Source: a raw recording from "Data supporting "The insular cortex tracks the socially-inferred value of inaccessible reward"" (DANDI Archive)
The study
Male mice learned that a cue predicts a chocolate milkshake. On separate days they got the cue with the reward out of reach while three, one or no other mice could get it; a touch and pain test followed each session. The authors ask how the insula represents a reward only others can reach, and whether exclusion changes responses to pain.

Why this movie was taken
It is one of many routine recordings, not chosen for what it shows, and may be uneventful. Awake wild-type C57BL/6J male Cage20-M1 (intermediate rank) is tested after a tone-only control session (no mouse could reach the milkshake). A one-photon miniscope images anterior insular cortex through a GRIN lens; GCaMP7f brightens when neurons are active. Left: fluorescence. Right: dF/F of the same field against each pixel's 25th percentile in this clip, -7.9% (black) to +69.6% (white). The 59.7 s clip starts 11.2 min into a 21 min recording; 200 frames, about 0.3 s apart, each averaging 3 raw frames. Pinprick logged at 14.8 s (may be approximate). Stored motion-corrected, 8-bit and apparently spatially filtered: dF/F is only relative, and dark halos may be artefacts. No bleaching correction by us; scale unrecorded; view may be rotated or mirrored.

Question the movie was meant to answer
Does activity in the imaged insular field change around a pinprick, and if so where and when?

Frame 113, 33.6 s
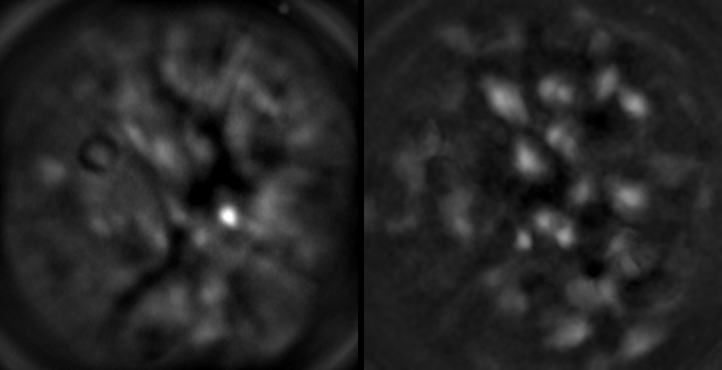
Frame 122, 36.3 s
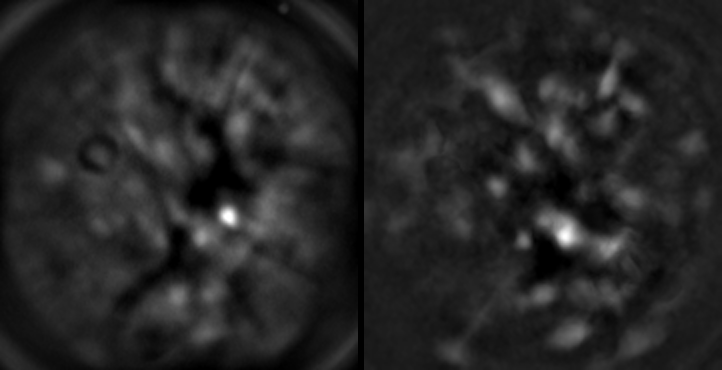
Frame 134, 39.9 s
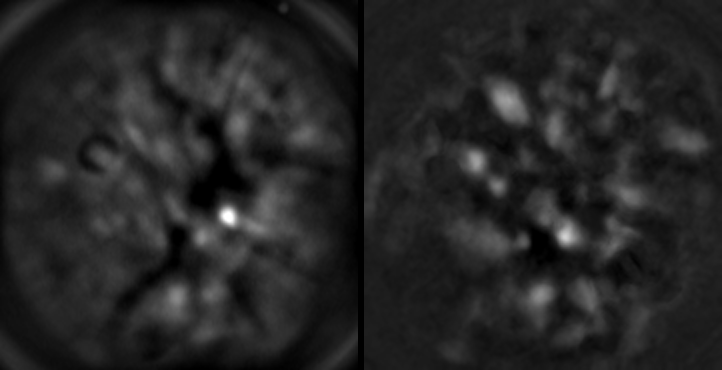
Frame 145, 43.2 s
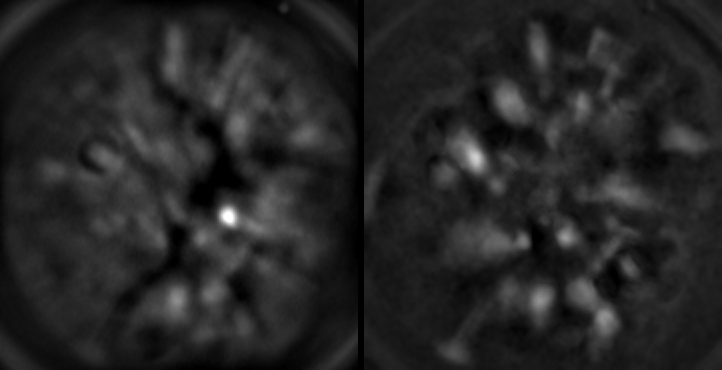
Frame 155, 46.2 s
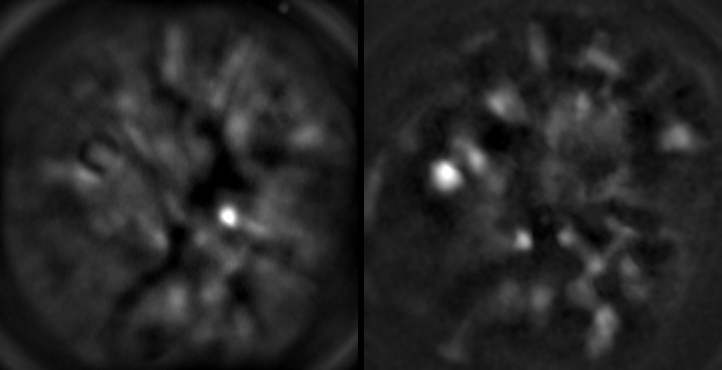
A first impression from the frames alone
Sources toward the lens edge change from arc-like to spoke-like shapes, as a focus shift through a GRIN lens could produce. Seen: several early peripheral signals lie along arcs around the field (bottom margin near 3-5 s; two elongated bottom sources near 33-36 s). From about 42 to 53 s, signals at the top, both sides and the bottom point along spokes from the centre, the brightest raw cell grows an outward tail, and raw texture becomes streaked. Established: GRIN lenses have off-axis astigmatism, so moving through focus can exchange tangential and radial elongation. Inference: the spoke pattern around the whole field suggests an axial focus change between roughly 36 and 45 s. That would give one cause to many streaks, angular outlines and new shapes treated separately in the notes, and would put some late 'recruitment' in doubt. It is judged by eye from a sample of frames.

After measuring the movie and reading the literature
Late spokes: staggered sources, focus change not excluded
Edge signals in this mouse brain movie become more spoke-like late on, partly because separate sources light up at different moments, and the movie alone cannot tell whether a small change of focus also contributes.

Two needed tests cannot be run: a focus sweep of this animal and a look at the uncorrected recording. Further checks also came out against my first, confident rejection of a focus change.

The first reader saw edge signals turn from arcs to spokes. The late spoke texture is real: the outer index rises from 0.08 to 0.24, on a measure that finds synthetic spokes and arcs. The arc-like start is not: the first 40 frames already score 0.145. Nor is it on all sides, as 3 of 8 sectors do not rise.

What is seen clearly is activity. All 6 late edge sources I measured brighten in separate steps, from frame 129 to 157, and 2 of the 6 (tail and right) have an earlier large rise in the same place. A spoke at the top is there in the first frame, fades and fires again in nearly the same outline. The brightest cell's 'tail' has its own timing. Three spots supply about 64% of the net rise. But lasting shape is firmly shown for only 1 of 5 repeated sources, and a test of 40 was too noisy to settle it.

Evidence for some focus change is not negligible. Of 48 patches, 27 become more radial together and 7 less, more than chance alignment gives (p=0.003); 4 of 5 other movies show no such change. Local brightness change does not predict it (rho 0.16). The image change resembles added radial and removed tangential blur, even in low-change pixels, more strongly than anywhere in the five other movies. Yet this accounts for only 5-7% of the change, weakens in the quietest pixels, and could come from tangential sources fading as radial ones brighten. Simulated radial blur makes no patch less radial, while 33% of real patches become so. Two vessel crops are stable; a third sharpens somewhat earlier.

I therefore put activity alone at about 55% and activity with a modest focus change at about 40%. Focus as the single cause is unlikely. The optics involved are known: GRIN astigmatism separates tangential and sagittal foci off axis and blurs edge neurons, though both papers are two-photon and static. That aberration causes the elongation here is inference. The source passages I read describe lateral motion correction only. The practical point is limited to this clip: late edge signals here deserve a focus check, but should not be dismissed.

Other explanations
1) Modest axial focus change about frames 115-152 added to activity (about 40%). For: synchrony; effect in low-change patches; exchange sign, with tangential coefficient negative in 8 of 8 and radial positive in 7 of 8 sectors; upper sector radial energy 14246->7172; upper vessel crop sharpens over frames 90-125. Against: staggered rises, 3 of 8 sectors flat, patches going the other way (7-10 of 48), 5-7% variance explained, lower-left and central vessel crops stable within about 6% (weak: a radial vessel is insensitive to radial blur). Fading tangential sources and growing radial ones would give the same exchange sign. 2) Shared behavioural or circuit drive starting several sources at 38-43 s: would give synchrony through activity; behaviour not available, not tested. 3) Lateral motion/registration (about 2%): two vessel crops, rim and dot move at most 0.25 px by block, but the stored movie is already motion-corrected. 4) A focus shift as the one cause of the whole pattern (<5%).

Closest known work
Nearest, PMC10838304 (opened by passages): GRIN astigmatism grows with field position and has separate tangential, medial and sagittal foci. Same optical principle; two-photon, static. PMC12048154 (opened by passages): long uncorrected GRIN endoscopes have strong astigmatism and blurred, dim edge neurons; two-photon, static. PMC7318612 (not opened, abstract): z-motion artefacts in awake multiphoton imaging. PMC5871355 (not opened, abstract): overlapping sources and background in one-photon microendoscopy. Left as new: only one clip's coordinated texture change, whose cause is unresolved.

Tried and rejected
Splices: mean stays 38.1-38.3, no jump. Debris-ring sharpness as focus measure: contaminated by an adjacent cell. Residual-image index: no early-late change for any of five centres. Brightest core as focus marker: axis ratio 1.17-1.21, centroid moves <0.9 px, but its area grows from 206 to 265 px late and it is near display saturation. Matching the same mouse's other session: correlation 0.41, too weak. Spiral 45-degree control gives a smaller exchange (0.44, -0.26). Centre shifts leave the exchange unchanged, but moved only the axis directions. A check returned nothing; rerun as a check. Processing: the baseline display (right panel) was not used. Averaging 3 raw frames cannot create a trend over seconds; fixed spatial filtering can sharpen outlines but not change them in time. Motion correction, especially non-rigid, could hide or reshape motion, and a 60 s excerpt could select a chance cluster; neither can be tested without the unprocessed recording.

